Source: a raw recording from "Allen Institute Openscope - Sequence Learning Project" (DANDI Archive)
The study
Head-fixed mice on a running wheel passively watch three 2 s greyscale natural movie clips (A, B, C) while two-photon microscopy images four visual cortical areas at two depths each, before, during and after training on the fixed order A-B-C. It asks whether cortical neurons come to predict a learned sequence, and whether this is common to several areas.

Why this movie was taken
One of many routine recordings, not chosen for its content. Awake female mouse 687158 (127 days, Cux2-CreERT2;Camk2a-tTA;Ai93), lateromedial visual cortex (LM), 178 µm deep, 54 min into its first training session, in the random-order part after 500 A-B-C repeats. GCaMP6f in upper-layer excitatory neurons brightens when a cell fires. Left: fluorescence, fixed contrast. Right: same field, dF/F against each pixel's median in this clip, 0% black to +40% white, so decreases and steady activity do not show; flickering speckle is noise. 142 frames, each averaging 4 raw frames, about 0.42 s apart, 0 to 59.33 s; 1.2 µm per pixel; motion-corrected by the authors, smoothed. Onsets (s): B -1.2, 0.8, 4.8, 6.8, 28.8, 40.9, 46.9, 48.9, 50.9, 54.9, 56.9, 58.9; A 10.8, 14.8, 16.8, 24.8, 30.8, 52.9; C 20.8, 34.9, 38.9, 44.9; grey 2.8, 8.8, 12.8, 18.8, 22.8, 26.8, 32.8, 36.9, 42.9. Mean wheel speed 0 cm/s, 1 cm/s from 54 s.

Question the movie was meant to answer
Which cells, if any, change in brightness, when, and does this relate to the clips or grey screen?

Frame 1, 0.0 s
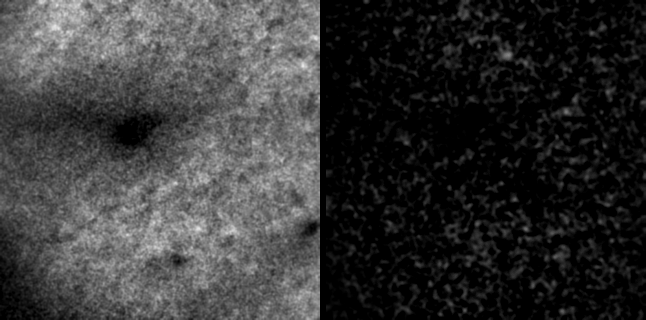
This is layer 2/3 of area LM, a higher visual area that receives strong input from primary visual cortex. Its Cux2-lineage excitatory neurons carry GCaMP6f: spikes open voltage-gated calcium channels, calcium binds the sensor, and the cell brightens within tens to hundreds of milliseconds, then fades over roughly a second. At about 0.42 s per frame, a short burst should therefore last only a few frames. The labelled dendrites and axons weave a bright, grainy neuropil in which few cell bodies stand out. The dark patch with its broad shade, and the smaller dark spots, are probably blood vessels, which lack sensor and block light from tissue below.

The experiment asks whether these cells merely respond to each clip or have come to predict what follows. After 500 A-B-C repeats, the random order breaks that expectation, though a response here could equally reflect image features, arousal or spontaneous firing.

Right now the mouse is standing still, 1.2 s into clip B, and the local network looks quiet. No soma-sized patch rises clearly above its own median; the faint specks, including a slightly stronger one in the upper part of the field, cannot be told from noise. Sparse firing is typical of layer 2/3, and steadily active cells would be hidden in dF/F.

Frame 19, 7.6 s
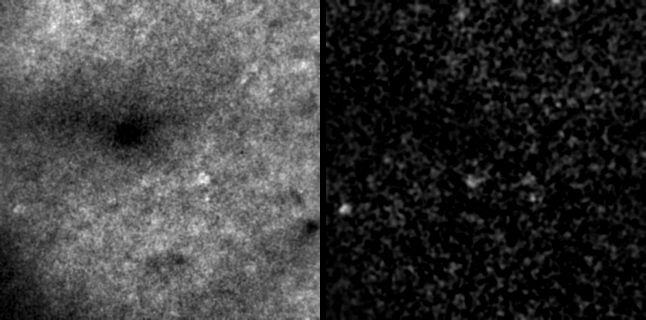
One layer 2/3 neuron, below and to the right of the large vessel, fires at the end of every B clip so far while most neighbours stay quiet, which is sparse activity with a repeatable time. It brightens at 0.8 s as the opening B ends, flares at 2.5 s (1.7 s into the next B) and saturates at 2.9 s, then jumps from baseline to the dF/F ceiling at 6.7 s, 1.9 s into the third B. Each burst probably loads its GCaMP6f with spike-driven calcium, which is then pumped out; the weak rise at 7.6 s is the tail of the 6.7 s burst. Two other somata, one toward the lower right and one beside the small lower vessel, flare with it at 2.9 and 6.7 s, which suggests shared input.

The timing fits late B images. B, grey and B followed these three clips, and the 6.7 s burst, like the 2.5 s rise, starts before its clip ends, so what comes next is unlikely to be the trigger. Learned expectation of C would have the same timing, and three clips cannot exclude chance.

A different cell near the upper edge saturates at 5.9–6.3 s, in mid-B, but not in the B before, so it is less reliable. The background falls most clearly once grey begins, perhaps from reduced neuropil input.

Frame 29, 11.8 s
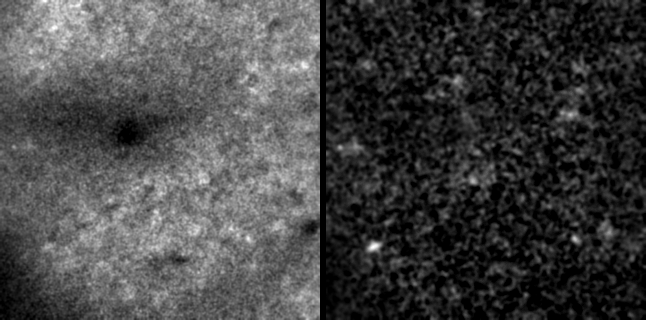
The layer 2/3 neuron below and to the right of the vessel fires again as B gives way to grey, the fourth B in a row to end this way. Its soma is near baseline at 8.4 s, 1.6 s into the clip, exceeds the 40% ceiling at 8.8 s, is still strong at 9.3 s, faint at 9.7 s and gone by 10.5 s, matching GCaMP6f loading and then releasing calcium. Its weak signal at 7.6 s was the tail of the previous burst. The lower-right partner rises only weakly this time and the one beside the small lower vessel does not, so the shared response varies. Earlier in the same B, a left-edge soma flares at 8.0 s. The repetition makes spontaneous firing an unlikely explanation for the first cell; late B images fit best, though learned expectation of C remains possible.

The wider tissue dims early in grey, begins to recover before A and rises further after A starts at 10.8 s. By 11.8 s the background is lifted and several scattered patches glow, the clearest toward the lower left and dark at 10.9 s. Visual drive from A probably recruits local neurites and a few somata, a different set from the B-end cell, though arousal could also lift the background. One A presentation cannot show selectivity or prediction.

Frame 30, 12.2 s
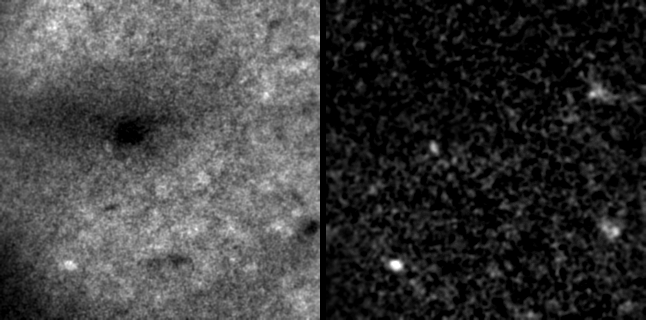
The active set of layer 2/3 neurons has changed within one frame, 1.4 s into clip A. A compact, probably somatic patch in the lower left now reaches the dF/F ceiling and stands out in raw fluorescence, as expected if spiking has loaded its GCaMP6f with calcium. It lies tens of micrometres from the lower-left patch of 11.8 s, so it is probably another cell. A faint patch toward the lower right strengthens, so that cell may have fired more, while new, weaker patches appear at the upper right and below the large vessel.

Most other glowing patches of 11.8 s have vanished and the background has fallen, although A continues. Brief, weak bursts could clear this quickly, and successive images in A may drive different neurons in turn, with neuropil input fluctuating alongside. The vessels keep their positions, so a large tissue movement is unlikely, though a slight change in depth cannot be excluded. One A presentation cannot show tuning in any of these cells.

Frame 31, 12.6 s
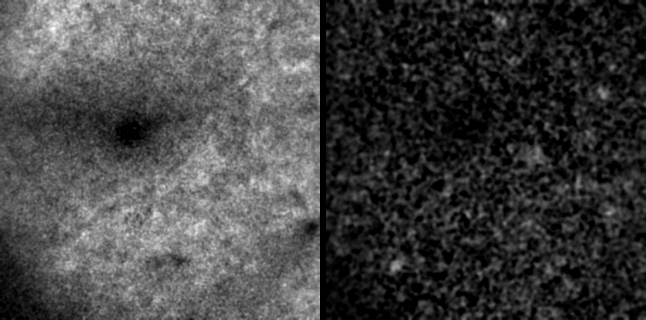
The layer 2/3 cells that lit up at 12.2 s are fading together while clip A is still running, 0.2 s before grey, so the end of the clip cannot be the cause. The lower-left soma drops to about half its previous rise, the lower-right and upper-right patches to faint remnants, and the one below the vessel is lost. Calcium extrusion and sensor unbinding can dim GCaMP6f this quickly after a short burst, and a partial, graded loss in the lower-left soma is what clearance predicts.

The background rises again as these somata fade, to about its level at 11.8 s. Neuropil input and local somatic firing therefore follow different time courses within A, as expected if much of the diffuse signal comes from many small neurites, including those of cells outside the imaged plane.

A faint, diffuse rise to the right of the vessel seems broader than a soma; it could be neuropil or an out-of-focus cell.

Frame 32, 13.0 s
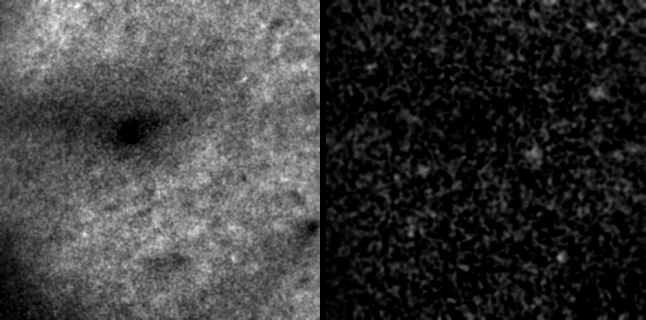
Layer 2/3 winds down as clip A gives way to grey, with at most one weak new cell. A compact, roughly soma-sized patch in the lower right, absent at 12.6 s, also shows as a small bright point in raw fluorescence, so a few spikes may have loaded its GCaMP6f, but it barely exceeds the surrounding speckle. With each frame averaging about 0.42 s, such spikes could follow late A images, A's offset or nothing visual. Training also made B the expected successor to A, but one weak event cannot reveal anticipation.

The lower-left soma has faded almost to baseline and the earlier lower-right patch is lost, completing a decay over two to three frames that calcium clearance explains. The rise to the right of the vessel persists and is now more compact, so it may be a real active cell, perhaps slightly out of focus. The upper-right patch lingers faintly. The background has dimmed, possibly because neuropil input is falling.

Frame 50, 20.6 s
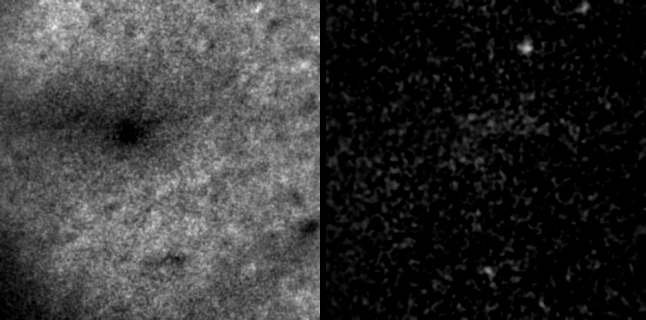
Clip A again coincides with activity in scattered layer 2/3 cells, and one lower-left soma now responds at the same phase of every A. It rises to about 20% at 16.0–16.4 s, from 1.2 s into the second A, and saturates at 18.1 s, 1.3 s into the third, where it also stands out in raw fluorescence before decaying by 19.4 s. It sits exactly where the 12.2 s burst occurred, 1.4 s into the first A, so the same cell probably responds to late A images with variable strength.

Other cells are less regular. An upper-left soma flares at 15.1 s, early in the second A. The patch to the right of the vessel, raised just after A ended at 13.0 s, rises weakly again at 16.8 s as the second A ends, alongside a stronger patch below the vessel. One upper-right soma is weakly active during grey at 14.3 and 19.4 s, possibly signalling A's offset, the missing B or spontaneous spikes.

The background is low in the grey after the first A and then fluctuates through the two A clips, highest at 16.8 and 18.1 s, so neuropil input is not steady within a clip. At 20.2–20.6 s, just before C, a different cell near the upper edge fires, so grey does not silence every neuron.

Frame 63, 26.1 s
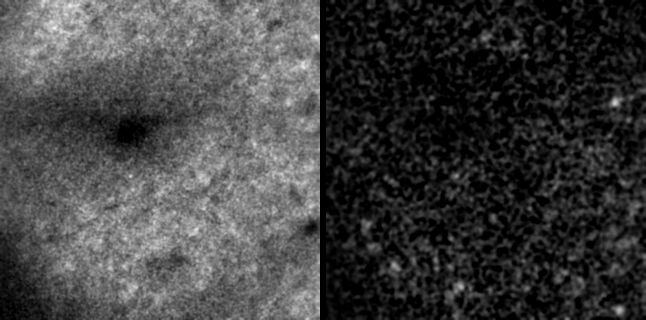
Clip A, following grey, again coincides with recruitment of a scattered group of layer 2/3 cells, the clearest grouping so far. The tissue is very quiet at 24.4 s, late in grey. By 25.2 s, 0.4 s into A, about five or six separate soma-sized patches glow, several also visible in raw fluorescence. The large vessel looks much the same, so synchronous visual drive is likely. By 25.7 s most have faded and others flare, notably at the upper right and lower left, and by 26.1 s weaker patches remain while the background rises further, so different neurons probably follow different images, alongside growing neuropil input.

During C, the background lifts at 21.5 s, falls by 22.3 s, when a left-edge soma saturates and two lower-right patches rise, and lifts again at 22.7 s. One low-lying soma bursts alone in grey at 23.6 s, perhaps spontaneously.

The lower-left soma that fired late in the first three A clips rises again at 26.1 s, 1.3 s into this one, but only to about 20%. Its timing is repeatable even though its strength is not, which favours drive by particular late A images with variable gain over chance firing.

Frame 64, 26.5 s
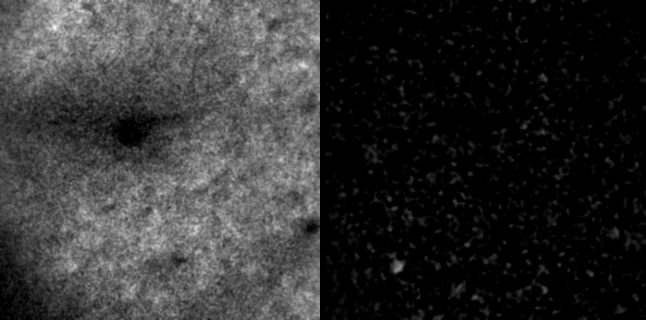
The wider layer 2/3 network loses its raised signal while one lower-left neuron stays active, 1.7 s into clip A. The background falls across the whole field and the small patches near the right and lower edges shrink to faint traces or vanish, 0.3 s before grey, so the clip's offset cannot be the cause. Falling neuropil input and GCaMP6f clearance are the likely reasons; the vessels hold their position and shape, so tissue movement is a weaker explanation.

The lower-left soma keeps roughly the rise it had at 26.1 s and now stands out because everything around it has dimmed. Holding its calcium against clearance suggests that it spiked over more than one frame. It is at the same site as the late-A responses at 12.2, 16.0 and 18.1 s, so all four A clips so far have been followed by activity in this cell from about 1.2–1.4 s after onset, weaker this time than in the first and third.

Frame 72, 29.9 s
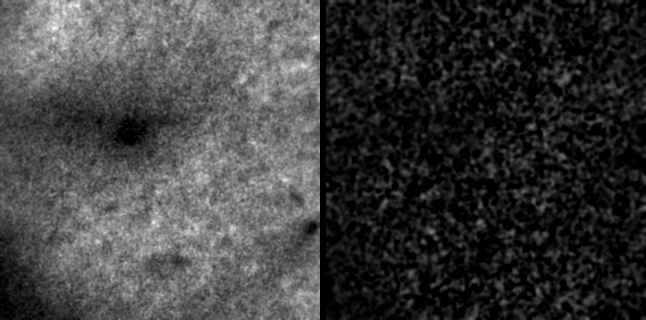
Layer 2/3 falls quiet after A but does not stay silent. The lower-left soma is near baseline by 26.9 s, consistent with rapid calcium clearance, and the field stays quiet at 27.8 s. At 28.2 s, 1.4 s into grey, a right-edge soma and a lower-left one flare moderately, the former also clear in raw fluorescence, with a weaker upper cell and a diffuse patch right of the vessel. They are lost by 28.6 s, when a different, low-lying soma fires near the end of grey. These bursts could be spontaneous, or reflect the B that training made likely after A; one omission cannot tell.

Then the diffuse signal rises, clearest at 29.9 s, 1.1 s into B, without a distinct bright soma. B may be driving neuropil. The slight rise at 28.6 s falls back before B begins, so the main lift follows B's onset, though arousal could contribute. The neuron that has marked late B in earlier clips is still at baseline, as expected this early in the clip.

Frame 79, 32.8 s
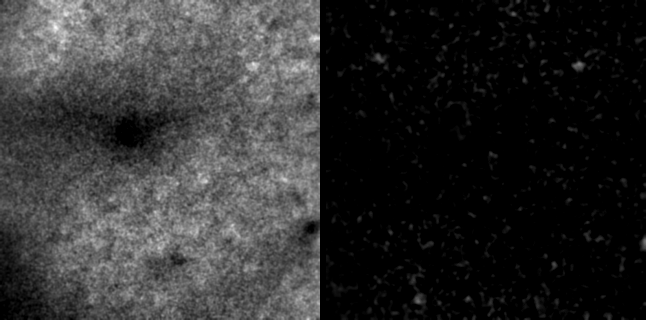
Layer 2/3 neurons fire in succession as B gives way to A, each time a different small set. An upper-right soma flares at 30.3 s, late in B. At 30.7 s, 1.9 s into B, the soma below and to the right of the vessel saturates in both signals, with weak rises in its lower-right partner and in the cell beside the small lower vessel; at 31.1 s it is a faint remnant beside a newly active neighbour. This is the same cell that fired as B ended at 0.8, 2.9, 6.7 and 8.8 s. B, grey or A can follow without changing its timing, so late B images explain it better than a reaction to unexpected A, though expectation of C is not excluded.

At 32.0 s, 1.2 s into A, about five somata light up together toward the lower right, as the background lifts, suggesting shared visual drive. All have faded by 32.4 s, when an upper-left soma saturates; it too is faint by 32.8 s. Such rapid losses fit short bursts and fast GCaMP6f clearance.

The lower-left late-A soma rises only weakly at 32.0 s, to about 16–18%, so its timing repeats for a fifth A but its strength varies. As grey begins, the background is very low, but it began falling while A was still on.

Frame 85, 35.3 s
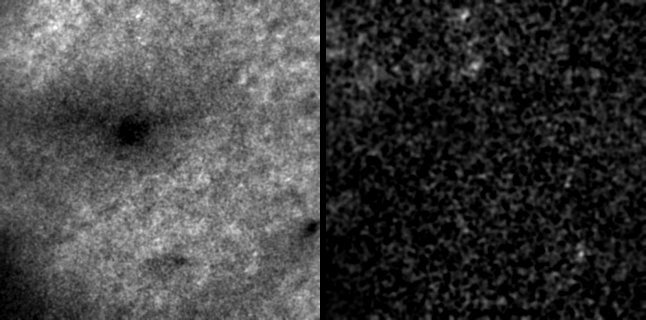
Layer 2/3 falls nearly silent through this grey screen, then its background signal rises as clip C arrives. By 33.2 s the faint patches left from A are gone, and no clear soma-sized burst appears until C. B usually followed A in training, so its absence evokes no visible response here, weakening the idea that the 28.2 s bursts signalled a missing B.

The diffuse lift is clear at 34.9 s, around C's onset, and stronger at 35.3 s, especially in the upper left. The large vessel looks much the same, so visual drive calcium-loading neurites is likelier than a depth shift, though arousal remains possible. The slow recovery through grey is too small to show anticipation.

By 35.3 s, 0.4 s into C, two compact patches near the upper edge and one at lower right brighten, probably somata starting to fire. One upper-edge cell lies where a soma fired in mid-B at 5.9–6.3 s, so it is probably not specific to C. Neither matches the upper-edge cell that fired just before the previous C.

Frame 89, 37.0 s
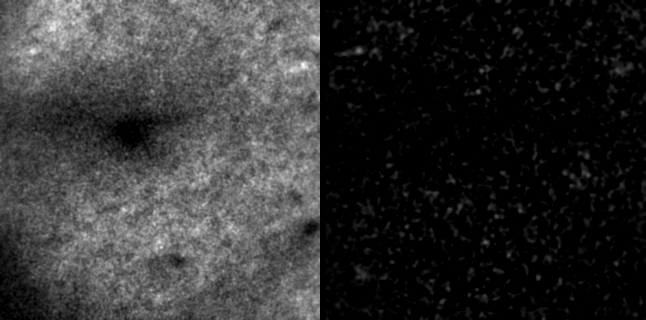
Clip C lifts layer 2/3's diffuse signal early and then recruits a sharp burst in a few upper-left neurons. The background dips at 35.8 s, while two upper-edge cells still glow weakly and the lower-right patch is lost, then lifts again at 36.2 s. In that frame, 1.3 s into C, two compact somata saturate in dF/F and stand out in raw fluorescence, with a weaker neighbour below them. Tight clustering suggests shared input, perhaps from late C images. During the previous C, a left-edge soma fired at a similar phase, but at a different site; one of the present pair lies where an upper-left soma fired early in A at 15.1 s, so C selectivity is doubtful.

By 36.6 s these cells are near baseline, 0.3 s before grey. The vessels hold their position, so a brief burst followed by calcium clearance explains the loss better than movement.

At 37.0 s, just into grey, the background is low. It began falling before C ended, but it had already dipped and recovered within the clip, so neuropil input fluctuates during C. No clear offset burst appears.

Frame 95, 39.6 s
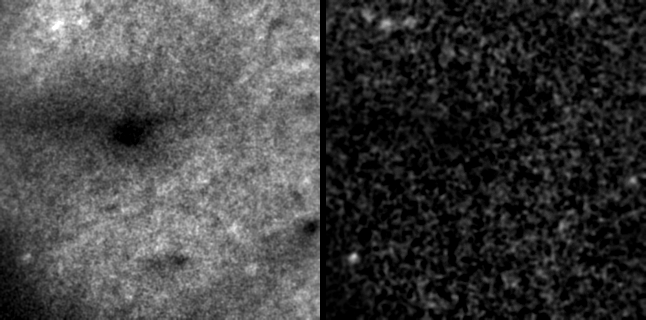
Layer 2/3 stays mostly quiet in grey, then recruits a scattered set of neurons as clip C returns. The diffuse signal rises briefly at 37.9 s, with one weak upper-left patch, and is gone by 38.3 s, so the background can change without a new clip, perhaps through arousal. At 38.7 s, about 0.2 s before C, a compact cell right of and above the vessel and another at the upper-right corner flare, and both have largely faded by 39.1 s. Grey hid what would follow, so spontaneous firing is as plausible as anticipation.

By 39.6 s, 0.7 s into C, the background is lifted, a lower-left soma is bright in both signals, and a right-edge patch and a small upper-left cluster glow. The tissue stays in register, so a neuropil response to C or arousal explains the broad lift better than sideways movement. The upper-edge cells that brightened early in the previous C do not recur, so an early C response in single cells is not repeatable here, even though the diffuse lift is.

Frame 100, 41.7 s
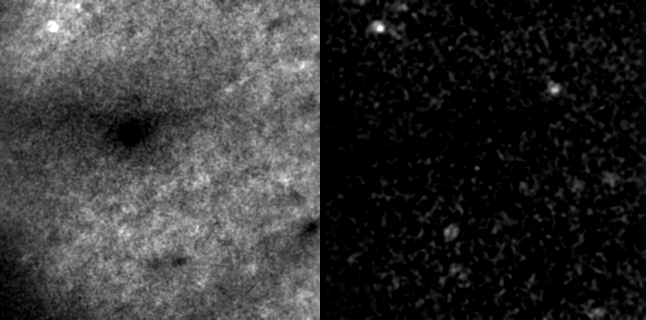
Layer 2/3 activity passes quickly between neurons as clip C gives way to B. By 40.0 s the lower-left soma and upper-left cluster have faded, leaving a diffuse patch right of the vessel. A right-edge cell, weak at 39.6 s, is bright at 40.4 s, late in C, suggesting added spiking. At 40.8 s, around the switch, a different right-edge soma and a low-lying one saturate in both signals, with several weaker patches and a strongly lifted background. One weaker patch lies where a low-lying cell glowed late in C at 22.3 s. This grouping suggests shared input, but it probably starts too early to be a reaction to B; late C images or arousal fit better.

At 41.2 s, early in B, a neighbouring right-side soma brightens further. By 41.7 s an upper-left soma brightens strongly and an upper-right one glows, while a lower cell forms a faint ring, as expected from nucleus-excluded GCaMP6f. The upper-left soma lies close to where the C cluster glowed, weakening C selectivity there if the cell is the same. The background has fallen back to about its median 0.8 s into B, so clips do not reliably keep neuropil raised.

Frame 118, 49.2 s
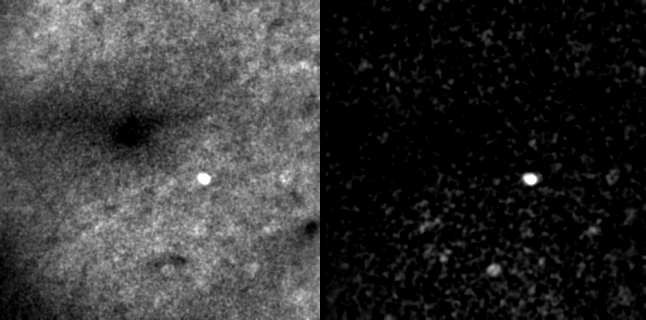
Layer 2/3 sinks into near silence during grey, then recruits changing sets of neurons through C and into two successive B clips. The neuron that fired at the end of every earlier B stays at baseline as this B ends at 42.9 s, its only failure so far. Other B-evoked somata have gone by then, and at 44.2 s, 1.3 s into grey, the network is near its quietest, with only one tiny right-edge spot. Early C brings just a modest diffuse rise at 45.4 s. By 46.7 s, late in C, about five or six scattered somata glow together, some as rings of cytoplasmic GCaMP6f; one is the low-lying site that also glowed late in C at 22.3 and 40.8 s, so drive from late C images is plausible.

At 48.0 s, 1.1 s into B, most of those cells are lost in a field-wide lift, and others fire, including a lower-right edge cell. At 48.8 s, 1.9 s into B, the soma below and to the right of the vessel jumps to the ceiling with both partners, and it still saturates at 49.2 s as they fade. It is the same cell that saturated as B ended at 30.7 s. Because it rises before the switch, late B images or learned expectation of C explain it better than C's absence.

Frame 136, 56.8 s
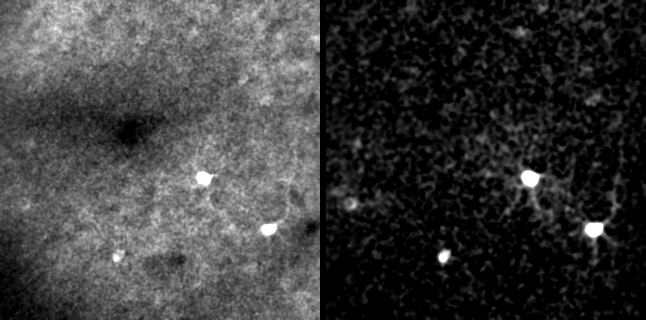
The layer 2/3 neuron below and to the right of the vessel fires late in three more B clips, so only one of ten complete or ending B clips so far has failed to engage it. It is at baseline by 50.1 s, saturates at 50.5 s, 1.6 s into B, and stays high to 51.3 s; it is fading at 51.8–52.2 s, saturates again from 52.6 s, 1.7 s into the next B, and is lost 1.4 s into A. It is only faint at 55.5 s, then saturates at 56.8 s, 0.1 s before B ends. Firing before the switch rules out C's absence as the trigger; late B images fit, though learned expectation of C remains possible.

The lower-right neuron joins at 50.9, 53.0 and 56.8 s, and the one beside the small lower vessel strongly at 50.9 and 56.8 s, suggesting shared drive. The lower-right cell also brightens alone at 54.7–55.1 s, from late A, so it is less selective. The lower-left late-A soma rises moderately at 54.3 s, 1.4 s into A, keeping its usual phase.

By 56.8 s the lower-right cell and the first have glowing proximal dendrites, probably as back-propagating spikes admit calcium. The mouse began moving slowly at 54 s, so arousal may amplify this burst, and a slight depth shift may improve dendrite focus.

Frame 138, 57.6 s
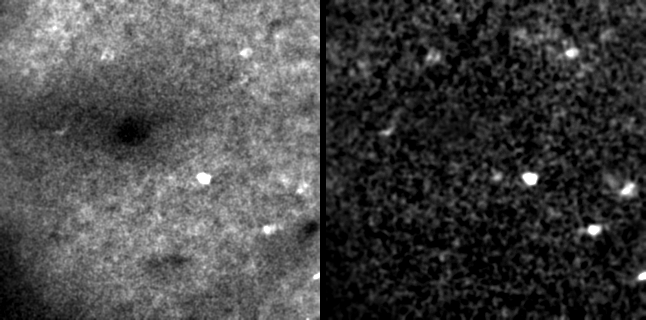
The late-B neurons hold their calcium into the repeated B clip, while a different set of layer 2/3 cells takes over around them. The cell below and to the right of the vessel still saturates at 57.6 s, 0.7 s into the new B, and its lower-right partner has only begun to shrink. A large spike burst followed by slow clearance would explain this, though continued firing is possible and the dF/F ceiling hides early decay. Their dendrites fade by 57.2 s, perhaps because thin processes clear calcium faster than somata, or because focus shifted.

The third late-B cell, beside the small lower vessel, fades sooner and is nearly gone by 57.6 s. At 57.2 s an elongated patch left of the large vessel and an upper-right one flare. By 57.6 s the first is dimmer and the second lost, and new patches glow in the upper part of the field and at the right edge, as the background lifts strongly, among the largest field-wide rises of the recording so far. Early B images probably contribute, but slow walking and arousal could too. The lingering signal began before the switch, so it cannot be read as surprise at the missing C.

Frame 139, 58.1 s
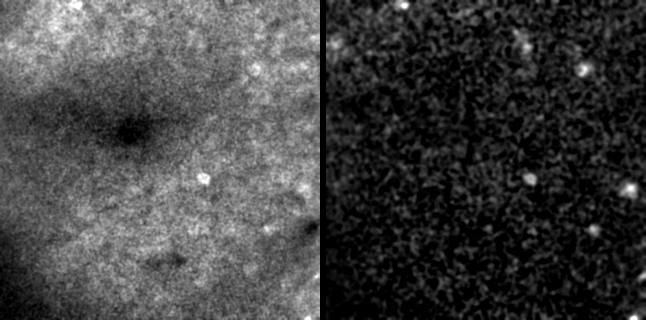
The two late-B neurons are now clearing calcium, while other layer 2/3 cells fire 1.2 s into the repeated B. The soma below and to the right of the vessel drops from the dF/F ceiling to a moderate glow, and its lower-right partner dims with it. This parallel decline favours slow clearance after the 56.8 s burst over continued firing. Neither cell shows renewed activity yet, but the strong bursts at 50.5 and 56.8 s came later in B, so this repeat has not tested them.

The upper cell active at 57.6 s is lost, and a distinct neighbour flares as a partial ring, as expected from GCaMP6f excluded from the nucleus. Another upper cell and small patches at the top edge and lower-right corner also brighten, while the right-edge cell stays bright. The vessel and late-B soma hold position, so changing recruitment is likelier than a large shift. Successive B images could drive it, but walking-related arousal or spontaneous firing remain possible.

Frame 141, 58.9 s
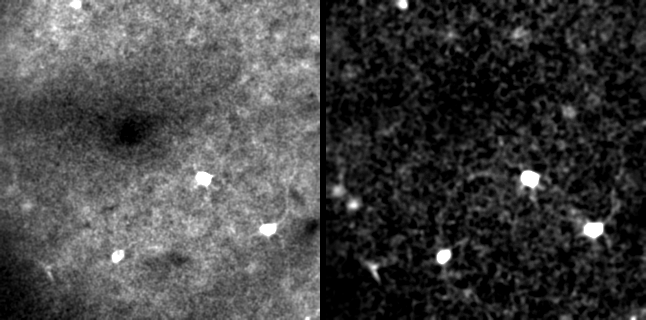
The late-B neurons fire again as the repeated B clip ends, passing the test that the previous frame left open. The cell below and to the right of the vessel and its lower-right partner both re-brighten at 58.5 s, 1.6 s into B, interrupting their decay, and saturate by 58.9 s, around the switch to another B. Because the rise starts before the switch, surprise at the missing C cannot have triggered it. Shared drive from late B images is the best explanation, though learned anticipation of C would have the same timing, and slow walking may amplify the response.

The third cell, beside the small lower vessel, joins them, faint at 58.5 s and saturated at 58.9 s. It is the same soma that fired with them at 2.9, 6.7, 48.8, 50.9 and 56.8 s, which strengthens the case for shared input. A left-edge cell also active at 6.7 and 56.8 s glows again. Faint processes leave the somata again and a separate forked one glows nearby, probably dendrites carrying calcium from back-propagating spikes. The vessels hold their shape, so I favour calcium over focus for these dendrites.

Meanwhile the right-edge cell has gone and a top-edge cell peaks at 58.5 s, so other neurons follow different timing.

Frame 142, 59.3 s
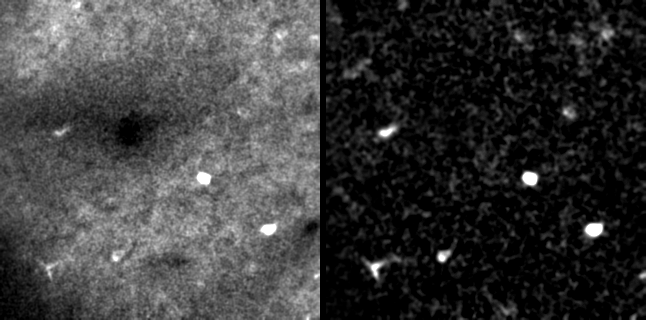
The two strongest late-B neurons hold their calcium 0.4 s into the next B clip, both still at the dF/F ceiling though slightly smaller, as after the 56.8 s burst. Their faint processes are lost, while the third cell, beside the small lower vessel, has dimmed and shrunk to a smaller bright spot with a short process, probably a dendrite. Faster calcium clearance from thin processes fits this. The background has dimmed and the large vessel looks darker and more compact, so a slight depth shift during walking could also contribute.

The forked process near the lower left brightens, and an elongated patch flares beside the vessel, exactly where one flared at 57.2 s, 0.3 s into the previous B. Two flares at the same early phase suggest a dendrite or cell responding to early B, but it was quiet early in B before the mouse walked, so movement or arousal may matter. The left-side patches of 58.9 s are gone.

The movie ends with the cell below and to the right of the vessel as the best evidence for clip-linked firing, late in ten of the eleven B clips that ended, with two partners that join less regularly. That repetition makes chance unlikely. Image tuning and learned anticipation of C remain unresolved, and arousal could change the response's strength but not explain firing before the mouse walked.

